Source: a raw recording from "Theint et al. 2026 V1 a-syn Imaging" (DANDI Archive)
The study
Lewy body dementias involve alpha-synuclein aggregates in cortical neurons and impaired visual perception. The authors inject primary visual cortex (V1) of Thy1-jRGECO1a mice with alpha-synuclein pre-formed fibrils, which seed aggregates, or a control solution, then image awake mice through a cranial window over the following months.

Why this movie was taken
It is one of many recordings collected to measure spontaneous and visually evoked activity. This one is spontaneous activity in front of a black screen, with no visual stimulus, 3 months after injection; the file does not say which injection. The mouse is head-fixed; the plane is in upper V1. Two-photon imaging shows jRGECO1a, a red calcium indicator that brightens in neurons and their processes when they fire; it does not report aggregates. Left: fluorescence. Right: same field, dF/F against each pixel's 30th percentile, 0% (black) to +64% (white); faint flickering grain is photon noise. The clip is 59.6 s from a longer recording (raw 10 Hz, 4 frames averaged, about 0.4 s per frame). Pixels are 1.1 µm. Frames are rigidly aligned; depth motion remains and bleaching is uncorrected. Orientation may be rotated or mirrored.

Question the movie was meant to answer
Which neurons and processes are active without visual stimulation, how often, and are they active separately or together?

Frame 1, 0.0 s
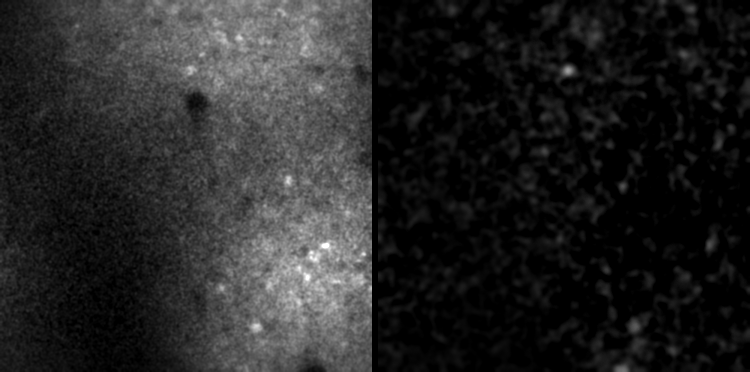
The tissue is upper V1 of an awake mouse. Its labelled cells are mainly excitatory pyramidal neurons, as is typical of Thy1 lines, and their dendrites and axons are packed into a diffuse neuropil. When a neuron fires, calcium enters through voltage-gated channels and binds jRGECO1a, which brightens quickly and fades fast: in V1 of Thy1-jRGECO1a mice the signal halves in roughly 0.11-0.18 s [PMC6181368], so a brief event should nearly vanish within one or two frames here. Without patterned visual input, V1 still fires through recurrent, thalamic and arousal-related drive. The recording asks whether that activity comes as isolated events or shared ones. Seeded alpha-synuclein could alter it, but this mouse's injection is unknown.

At this moment the network is mostly quiet, with sparse activity. One compact structure beside the round dark gap, probably a blood vessel in cross-section, stands clearly above its own baseline, consistent with recent firing. A weaker rise coincides with a bright spot in the lower part of the field, and another sits at its lower edge. The spots are about 10 µm across, as expected for cell bodies, though thick dendrites cut across could contribute. The brightest cluster of structures shows little dF/F, so its brightness probably reflects indicator level or resting calcium rather than a current burst. The dim flank is probably shadowed by an overlying vessel or poorly labelled, so silence there is weak evidence of inactivity.

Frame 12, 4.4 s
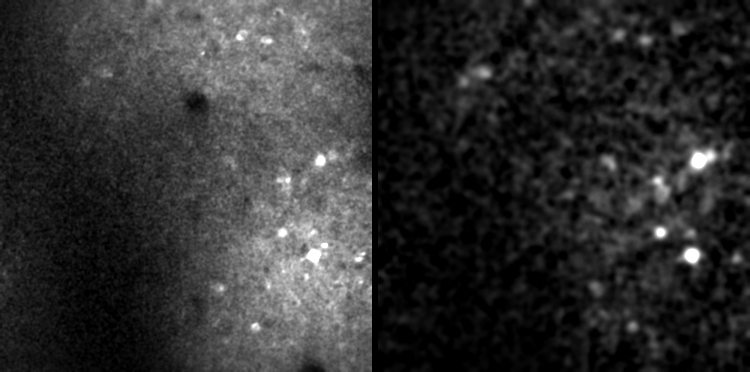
V1 moves from scattered, brief firing to a shared burst. At 0.8 s one structure near the lower edge flares, with weaker neighbours, and it is still active at 1.2 s and dark by 1.6 s, when a different few are active. Others take over at 2.0 s, one of them near the far edge, and one upper-field cell stays active through 2.4-2.8 s before V1 falls nearly quiet. The burst then builds over about 0.8 s: several structures in the well-labelled region are already rising at 4.0 s, and by 4.4 s two of them reach the top of the dF/F scale, about a dozen are active, and weaker rises appear in the upper field and the dim flank. The surrounding neuropil also lifts by about 8 %, as expected if many dendrites and axons were receiving or carrying the same input.

A common drive, such as recurrent excitation or an arousal shift, probably recruited these cells, though behaviour is not shown. Two structures active at 1.6 s, one in the upper field and one in the bright region, return together at 4.0-4.4 s, hinting at a shared ensemble, but two coincidences prove little. Depth motion seems unlikely to explain such selective, large rises. The brightest cluster, earlier low in dF/F, does contain responsive neurons.

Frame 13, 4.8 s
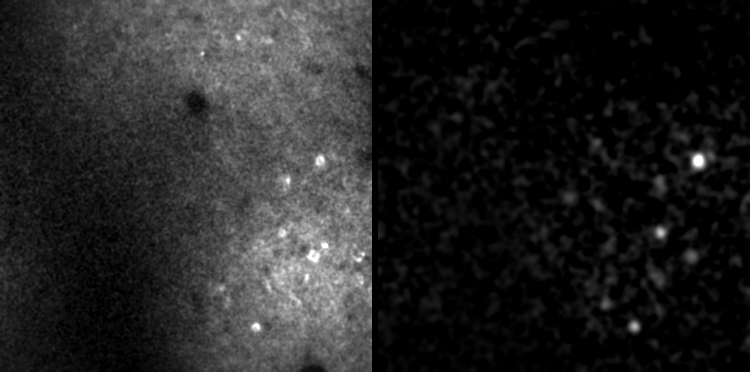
The shared burst ends within about 0.4 s, but its members do not switch off together. The active structures in the upper field and dim flank return to near baseline, the brightest cluster's responsive cell falls from the top of the scale to a faint remnant, and the neuropil lift disappears, as expected if the common drive was brief. Such a drop is what jRGECO1a should show once spiking stops, since its signal halves in well under 0.4 s in this mouse line [PMC6181368]. One cell in the well-labelled region, by contrast, stays at the top of the scale while its immediate neighbour nearly goes dark, so it is probably still firing. A second cell on the cluster's inner side also stays active, and the structure lower in the field strengthens as the others fall, suggesting later or separate spiking rather than leftover calcium.

Several structures now show a bright rim around a darker centre, which fits cell bodies with indicator in the cytoplasm and little in the nucleus. The network's brief common drive therefore leaves a few neurons with activity of their own.

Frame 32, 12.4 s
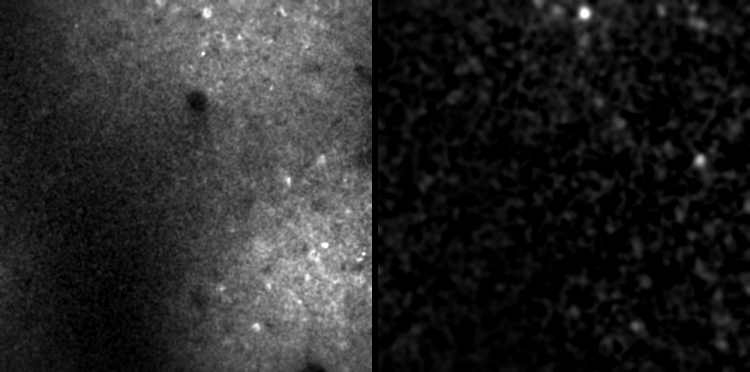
V1 shifts from the shared burst to staggered firing, with its strongest activity moving to the upper field. The cell that outlasted the burst falls to about half by 5.2 s, flickers at 6.0 and 6.8 s and then fires strongly again at 8.0-8.4 s, so it is a repeatedly active neuron rather than one clearing old calcium. It is already falling at 8.8 s, when the neuropil lifts broadly, most in the upper field, and the lower cell fires.

One upper-edge cell then stays active almost without a break from 9.2 through 12.4 s, so it probably fired repeatedly. A second upper cell is bright at 10.0 s and gone by about 11.2 s, while a cell beside the cluster and the lower-border cell are active together at 9.2 s. At 10.8 s about a dozen compact structures are raised at once, as many as in the burst, though mostly weakly. The outlasting cell returns at 11.6-12.4 s, with only a weak rise in the lower cell.

These partners overlap loosely, which argues against one fixed ensemble. The tissue's fine structure stays much the same, so a change of plane is not needed to explain the upper field's activity.

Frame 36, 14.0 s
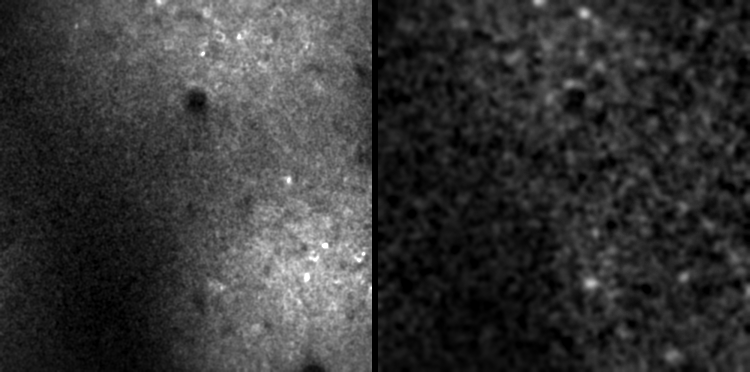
V1 drops from staggered single-cell firing into near silence, then receives a second field-wide lift. The cell that outlasted the first burst is dark by 12.8 s, and the persistent upper cell nearly so by 13.2 s, when a different cell in the well-labelled region flares. That cell is near baseline by 13.6 s. Ends this abrupt are ordinary for jRGECO1a in this mouse line, so they fit brief firing that simply stopped.

At 14.0 s the whole field brightens by about 10 %, as much in the dim flank as in the labelled tissue once the damping of dim areas in the dF/F display is allowed for. Shared synaptic input or axonal activity, perhaps from an arousal change, could do this, but so broad and even a rise could also be partly optical. Only a few compact structures rise above it, including the upper cell again; the outlasting cell does not. The lift is thus larger than at 4.4 s but recruits fewer cells, so diffuse signal and local firing are not tightly linked. The bright crescent beside the still-dark vessel suggests slight tissue movement there, which may contribute.

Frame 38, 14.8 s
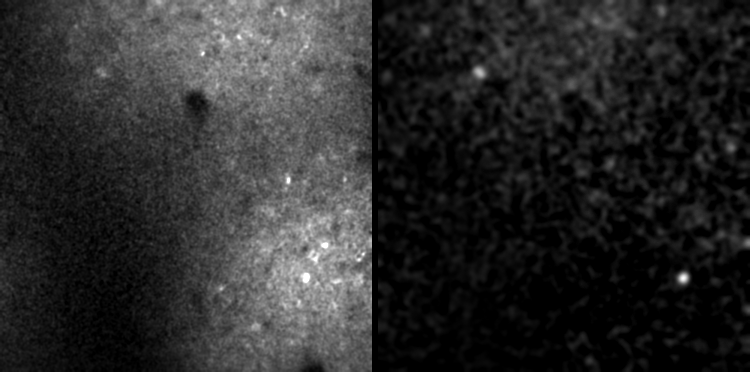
V1 shifts from the field-wide lift to a few cells active on their own. The structures that rose above the neuropil at 14.0 s have mostly faded by 14.4 s, while others take over. One near the far edge of the well-labelled tissue flares and largely fades by 14.8 s, and one near the dim flank of the upper field appears and persists. A cell in the brightest cluster climbs from a weak rise to near the top of the dF/F scale over 0.8 s. That is slower than the indicator's rise to a single spike, so it probably kept firing and accumulated calcium as its surroundings dimmed.

The neuropil signal drops first around that cluster and lingers in the upper field, where it peaks at 14.4 s, so shared input may be ending unevenly. Landmarks in both regions keep their appearance, so a change of plane is unlikely to account for the cell's ramp. These separate time courses again favour staggered firing over one synchronous group.

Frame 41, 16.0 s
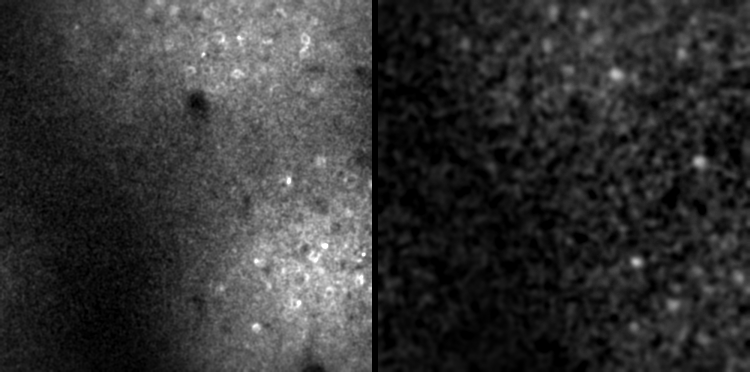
V1 passes through a moment at 15.2 s with almost no compact activity, although diffuse brightness stays above its quiet level, and then enters another field-wide rise. The cell in the brightest cluster falls to a faint remnant, and the active cell beside the dim flank disappears. By 15.6 s many small structures brighten together in the upper field and cluster, and the diffuse lift reaches about 9 % by 16.0 s, close to that at 14.0 s. Most structures stay well below the earlier burst's peak.

Shared excitatory or arousal-related input could produce this, but behaviour is not shown. Rimmed cell bodies stand out in both regions; because resting cells are dim, they may show simply because they are active, and the fixed landmarks give no sign of a clear plane change. Real firing is best supported by separate time courses: one cluster-side cell strengthens through 16.0 s while its neighbour fades, and the cell that outlasted the 4.4 s burst becomes active again.

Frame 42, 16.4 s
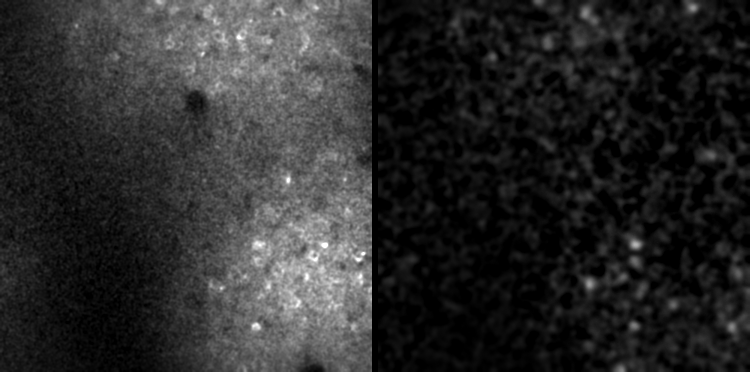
V1's field-wide rise collapses within 0.4 s, leaving scattered signals mainly in the brightest cluster and along the upper edge. The neuropil lift falls by more than half and is nearly gone across the middle of the field. The prominent upper cell drops to baseline, and the cell that outlasted the 4.4 s burst leaves only a faint remnant. If common input drove part of the rise, it has ended, and jRGECO1a clears fast enough in this mouse line for cells to empty between two frames.

Two cell-like structures now appear at the cluster's edge as the others fade. One lies beside the cluster-side cell that had strengthened, which now fades. Cells in this tissue are often dim at rest, so an outline that comes and goes with dF/F need not mean that the plane moved, and the persistently bright spots keep both place and form. The apparent hand-over between neighbours is therefore plausibly staggered firing, though one frame cannot prove it.

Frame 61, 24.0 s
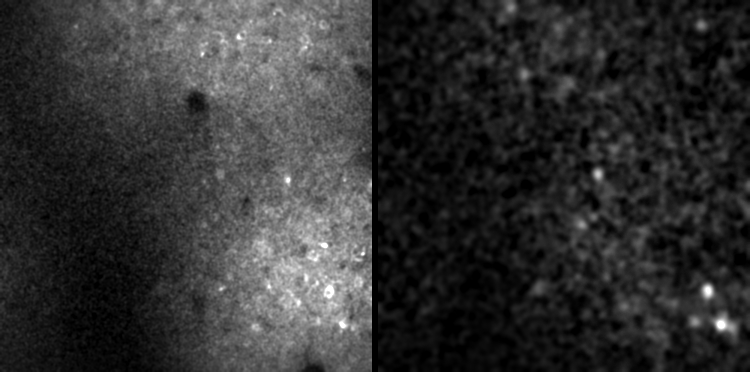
After the rise collapses, V1 falls into a near-silent phase at 17.2-17.6 s, rebounds sharply, and then returns to firing by one or a few cells at a time. The whole field, dim flank included, dims by about 7 % and at 18.0 s brightens to about 9 % above its quiet level, with several structures active. Swings this fast and even could combine network input with optical change. At 18.4 s the cell that outlasted the first burst fires with one near the far edge.

A cell near the lower edge is active at 18.8-19.6 s, in the same place as the flare at 0.8 s. One in the well-labelled tissue peaks at 20.0 s and one in the upper field at 21.6 s, as a diffuse lift of about 8 % holds until 22.4 s. These staggered peaks favour separate firing.

At 24.0 s two neighbouring far-edge cells brighten together. One had already been strong at 18.4 and 22.4 s without the other, so local input may pair them briefly rather than lock them together.

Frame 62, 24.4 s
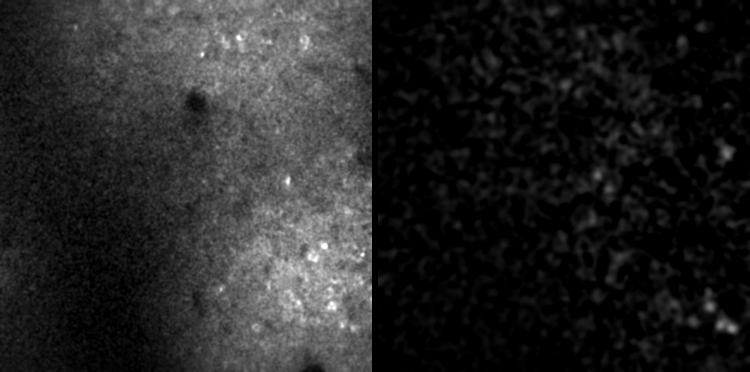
V1's brief paired activity fades within 0.4 s, as expected if both cells stopped firing, because jRGECO1a in this mouse line loses most of its signal between two frames. Of the two neighbouring cells that were bright together, the upper one loses its dF/F and much of its rimmed outline, which resting indicator alone may be too dim to show. A weaker structure appears just beside it, at the place of the cell that peaked at 20.0 s, and the lower cell's strong signal shrinks to two weak adjacent spots. Activity in this patch of tissue may thus be passing between close neighbours, though the signals are too weak to be sure.

The middle-field structure also falls to a weak remnant, and the background sinks by about 7 %, even in the dim flank, so a field-wide change accompanies the end of local firing. Only a faint new rise appears near the far edge of the tissue, with no sign of a shared burst. The landmarks keep their form, so the pairing at 24.0 s can stand as a candidate for common local input.

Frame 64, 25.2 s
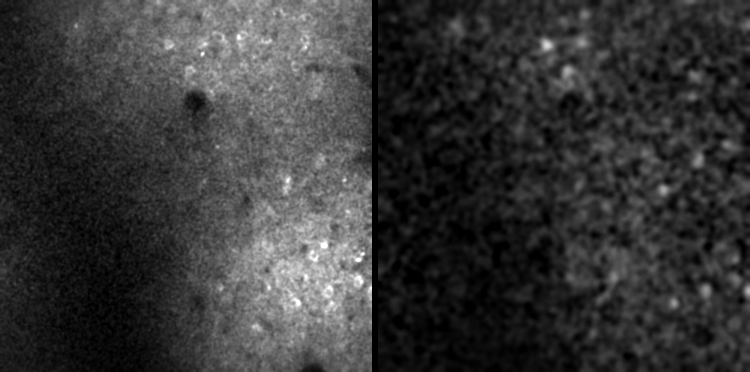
V1 moves from a few local signals to another field-wide rise. The small group of active structures near the far edge of the brightest region is almost gone by 24.8 s, and neuropil dF/F stays low until the field brightens by about 11 % at 25.2 s, with about 7 % in the dim flank. Common excitatory or arousal-related input could produce this, but so even a rise may be partly optical.

Many rimmed cell bodies show together, in both the upper field and the cluster. Some may be newly active cells that are dim at rest. The bright landmarks and overall fine structure match the preceding frames, so a large change of plane is unlikely, though a slight one cannot be excluded.

The best candidates for real firing are one upper cell and one at the tissue's far border, both already raised at 24.8 s, before the broad lift; the upper cell strengthens further. A short streak beside the cluster may be an active dendrite. Although the diffuse lift exceeds that at 4.4 s, only about seven compact structures stand out and none is as strong, so it is not a burst of the same kind.

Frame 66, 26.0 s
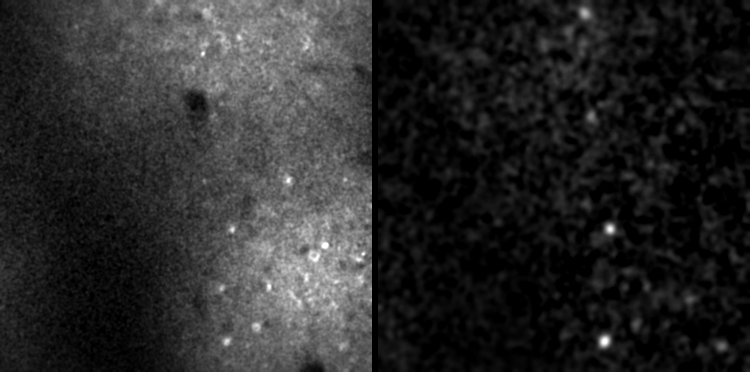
V1's field-wide rise breaks up into a few strong local signals. At 25.6 s neuropil dF/F has weakened, while several upper-field structures are brighter and two others emerge, one at the edge of the brightest cluster and one near the lower border of the tissue. By 26.0 s the background has fallen almost everywhere, yet those two strengthen together to near the top of the scale. Their two-step rise against a falling background makes neuropil contamination unlikely and fits continued spiking in two separate neurons.

Both lie where signals rose together at 9.2 s, and the lower-border cell was also active at 0.8 and 19.2 s. The pair may therefore share input at times, while each can also fire alone. Both emerge as filled spots in raw fluorescence too, as a dim resting cell would on firing, and the surrounding landmarks do not show a clear plane shift.

The upper-edge cell that fired for several seconds before 12.8 s is active again from 25.6 s, but most of its neighbours fade.

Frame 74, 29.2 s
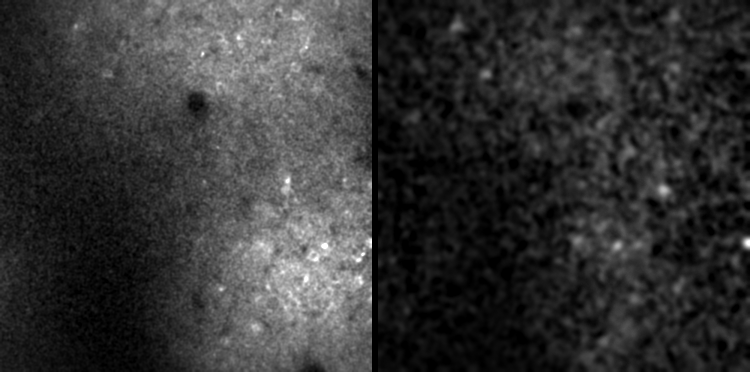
V1 continues with brief, changing sets of active cells, then swings from a deep trough into another field-wide lift. Both structures that were strong at 26.0 s are gone by 26.4 s, as expected if they stopped firing, given how fast jRGECO1a clears in this mouse line. A few structures near the tissue's far edge are active instead.

An upper-field cell, in the place of one active at 16.0 s, is bright at 27.2 s and weak at 27.6 s, while its outline remains faintly in raw fluorescence; this is good evidence for real firing followed by calcium clearance.

The whole field then dims to about 7 % below its quiet level at 28.4 s and recovers to about 10 % above it by 29.2 s. Shared input may contribute, but so large a swing within 0.8 s, present in the dim flank too, could be partly optical. Weak signals emerge in the upper dim flank, confirming that some labelled structures there can be detected. A cell-like structure appears beside a persistently bright spot, probably firing. A structure at the field border, seen at 27.6 s, returns, but movement across the border could mimic repeated firing.

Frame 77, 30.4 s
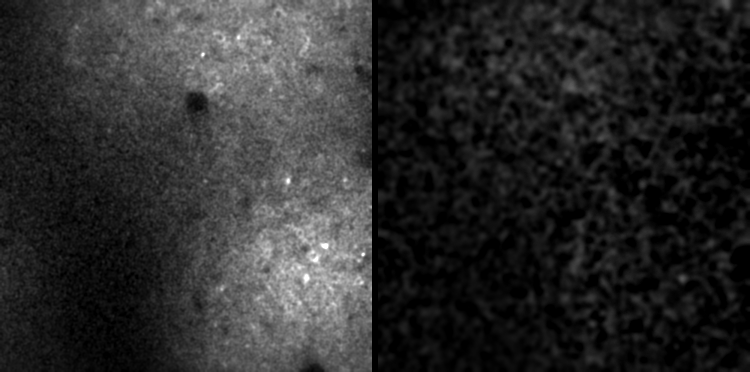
V1's compact activity stops altogether, although the diffuse signal does not fully subside. Neuropil dF/F falls by 29.6 s, first in the brightest region, and at 30.4 s the field still lies about 3-4 % above its quiet level, so shared input may have waned without ending.

The local signals end at different times. The border structure weakens at 29.6 s and is gone by 30.0 s. The cell-like structure beside the persistently bright spot holds its dF/F through 29.6 s, then vanishes within a frame, which fits firing that continued to 29.6 s and then ceased. In the upper dim flank, one structure strengthens at 29.6 s as its surroundings dim and has largely faded by 30.0 s, a brief firing event of its own.

The absence of spots is probably real: several rimmed cell bodies in the upper field and the brightest spots remain in raw fluorescence with almost no dF/F. Those spots therefore mark high resting signal, not current firing.

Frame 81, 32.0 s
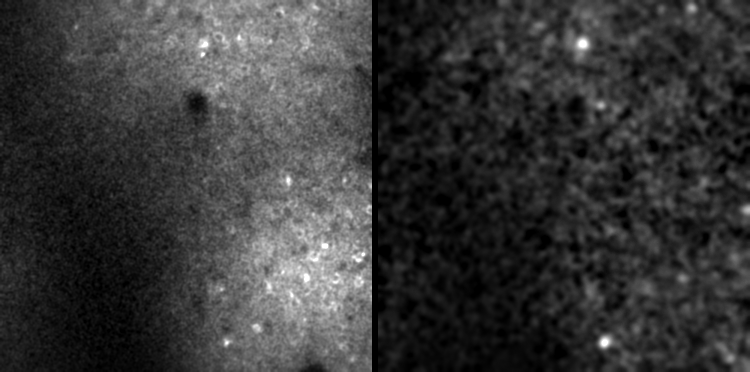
V1 leaves its pause for staggered firing by single cells, ending in a strong field-wide lift. Almost no compact activity shows at 30.8 s. At 31.2 s an upper-field cell and one in the well-labelled tissue flare together. By 31.6 s the latter has lost its dF/F, while the upper cell keeps a weak signal. A neighbour of the upper cell is active at 31.6 and 32.0 s, while the background first falls and then lifts; this independent course favours separate firing. The cell that outlasted the 4.4 s burst also fires briefly at 31.6 s, with a short tail that may be its dendrite.

At 32.0 s the field brightens by about 12 %, with about 9 % in the dim flank, yet only a few compact structures stand out. The vessel outline looks stretched, so slight movement may contribute to the lift. The new flare near the lower border coincides with the place active at 0.8, 19.2 and 26.0 s, and a cell body beside it stays visible without a comparable rise, so this is probably the same neuron firing again.

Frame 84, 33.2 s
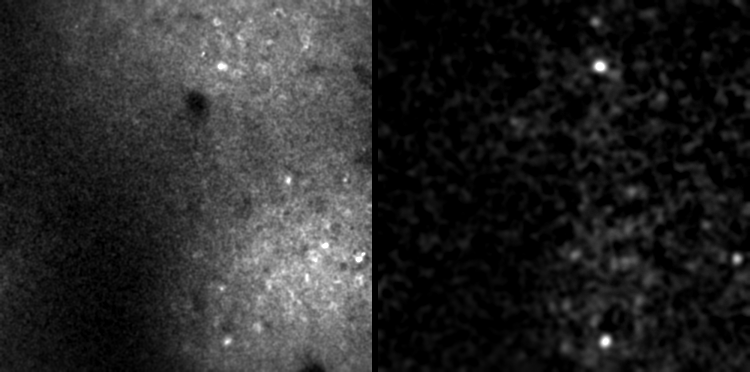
V1's network-wide activity wanes while two structures stay strongly active. The one near the lower border holds near the top of the dF/F scale from 32.0 through 33.2 s, and the cell body beside it remains visible without a comparable rise. Because the signal from one spike halves within about 0.2 s in this mouse line, it must have kept firing. An upper-field cell appears at 32.4 s, strengthens by 32.8 s and is still near its peak at 33.2 s as neuropil dF/F falls, which also indicates sustained spiking.

Other signals are briefer. Two neighbouring cluster cells rise mainly at 32.4 s, and two cells near the tissue's inner and lower edges peak at 32.8 s. Their outlines come and go with their dF/F, as expected for cells that are dim at rest and brighten only when they fire. The upper cell active at 32.0 s has also gone by 32.4 s, which fits a short event. Two long bouts against many short ones, with no common timing, favour separate firing as the shared lift fades.

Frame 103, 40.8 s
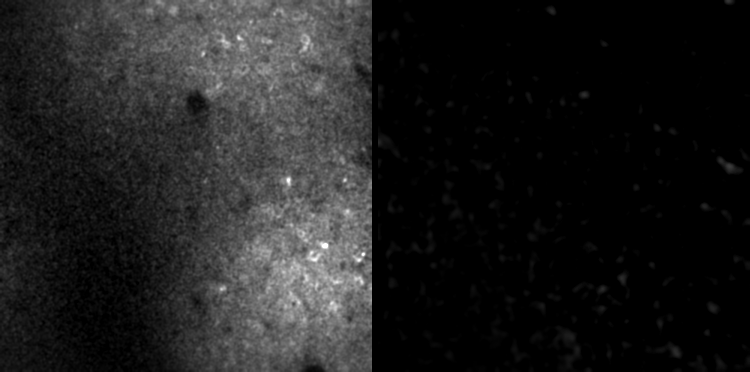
V1 winds down from sustained local firing to near-silence, with two shared events on the way. The lower-border cell weakens at 33.6-34.0 s, flares again at 34.4 s and is gone by 35.6 s; a course this long needs continued, waning spiking, not calcium clearance alone. The upper cell fades over about 0.8 s after 33.2 s.

Neuropil dF/F lifts at 34.8-35.6 s, most in the upper field, while a rimmed cell at the cluster's lower side rises strongly at 35.6 s. At 37.6 s about eleven compact structures become active together with only a small neuropil lift. They include the cluster cell that topped the 4.4 s burst, the lower-border cell and its occasional partner beside the cluster, so some members of earlier events recur. At 39.6 s a far-edge cell, in the place active at 20.0 s, flares almost alone, stays active at 40.0 s and is gone by 40.8 s.

Rimmed upper-field cells and resting-bright cluster spots remain visible at 40.8 s without clear dF/F. The whole field, including the dim flank, has dimmed by 6-7 %, as in the troughs at 17.2 and 28.4 s, so reduced network input and an optical change are hard to separate.

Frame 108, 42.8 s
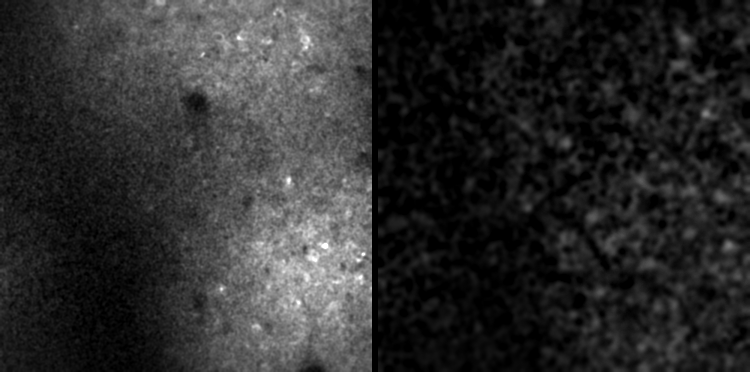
V1 leaves its trough for a weak, uneven lift with a few small local signals and no shared burst. Neuropil dF/F begins to return at 41.2 s, peaks broadly at 41.6 s, falls back, then lifts again by 42.8 s. Modest shared input could do this. Thin dark lines appear in dF/F at 42.8 s, perhaps capillaries shifting slightly or blood cells passing, but the surrounding cells look unchanged, so a sizeable plane change is not evident. The recovery shows that bleaching, which does not reverse, was not the main cause of the loss of grain at 40.8 s.

The best candidate for real firing is a structure at the lower border, strongest at 41.6 s and fading through 42.4 s. The indicator clears faster than that, so the cell probably fired on weakly as it faded. A small structure near the tissue's inner edge persists faintly from 41.6 to 42.4 s as the neuropil falls, perhaps with repeated firing. A cluster-edge structure stands out only at 41.6 s, as a brief event would. The resting-bright cluster spots again show little dF/F.

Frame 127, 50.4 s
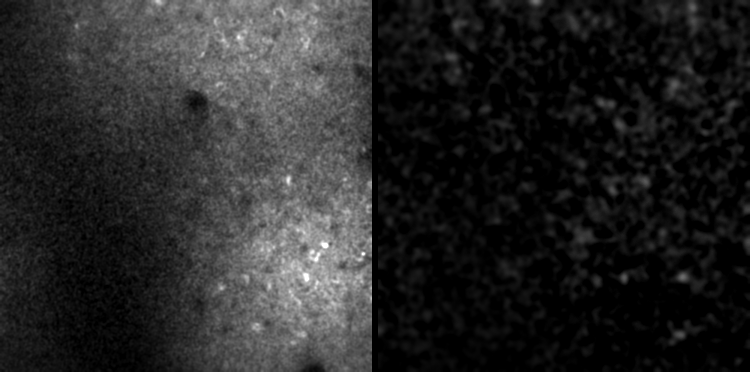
V1 passes through one more field-wide lift and then returns to sparse firing by single structures. At 43.6 s the field brightens by about 9 %, dim flank included, with only about three compact structures active. Neuropil dF/F then fades unevenly to near-silence at about 48.0 s and partly recovers at 48.8-49.2 s.

The strongest local signal, beside the persistently bright spot between the upper field and the cluster, starts as the lift fades, peaks at 44.4 s and lasts through 45.2 s. This is much longer than one calcium transient, so that cell probably fired repeatedly. At 46.8 s the cell that outlasted the 4.4 s burst and a cluster-side cell active with it then are raised together again, a sign that they sometimes share input.

An upper-field cell rises at 48.0 s against a silent background and loses its dF/F by 49.2 s. A cluster structure rises weakly at 44.0, 48.0 and 50.4 s, suggesting recurrent activity. An upper-field cell and one near the lower border are active at 49.2 s and weak or gone by 50.4 s. These largely staggered peaks favour separate firing over a synchronous ensemble.

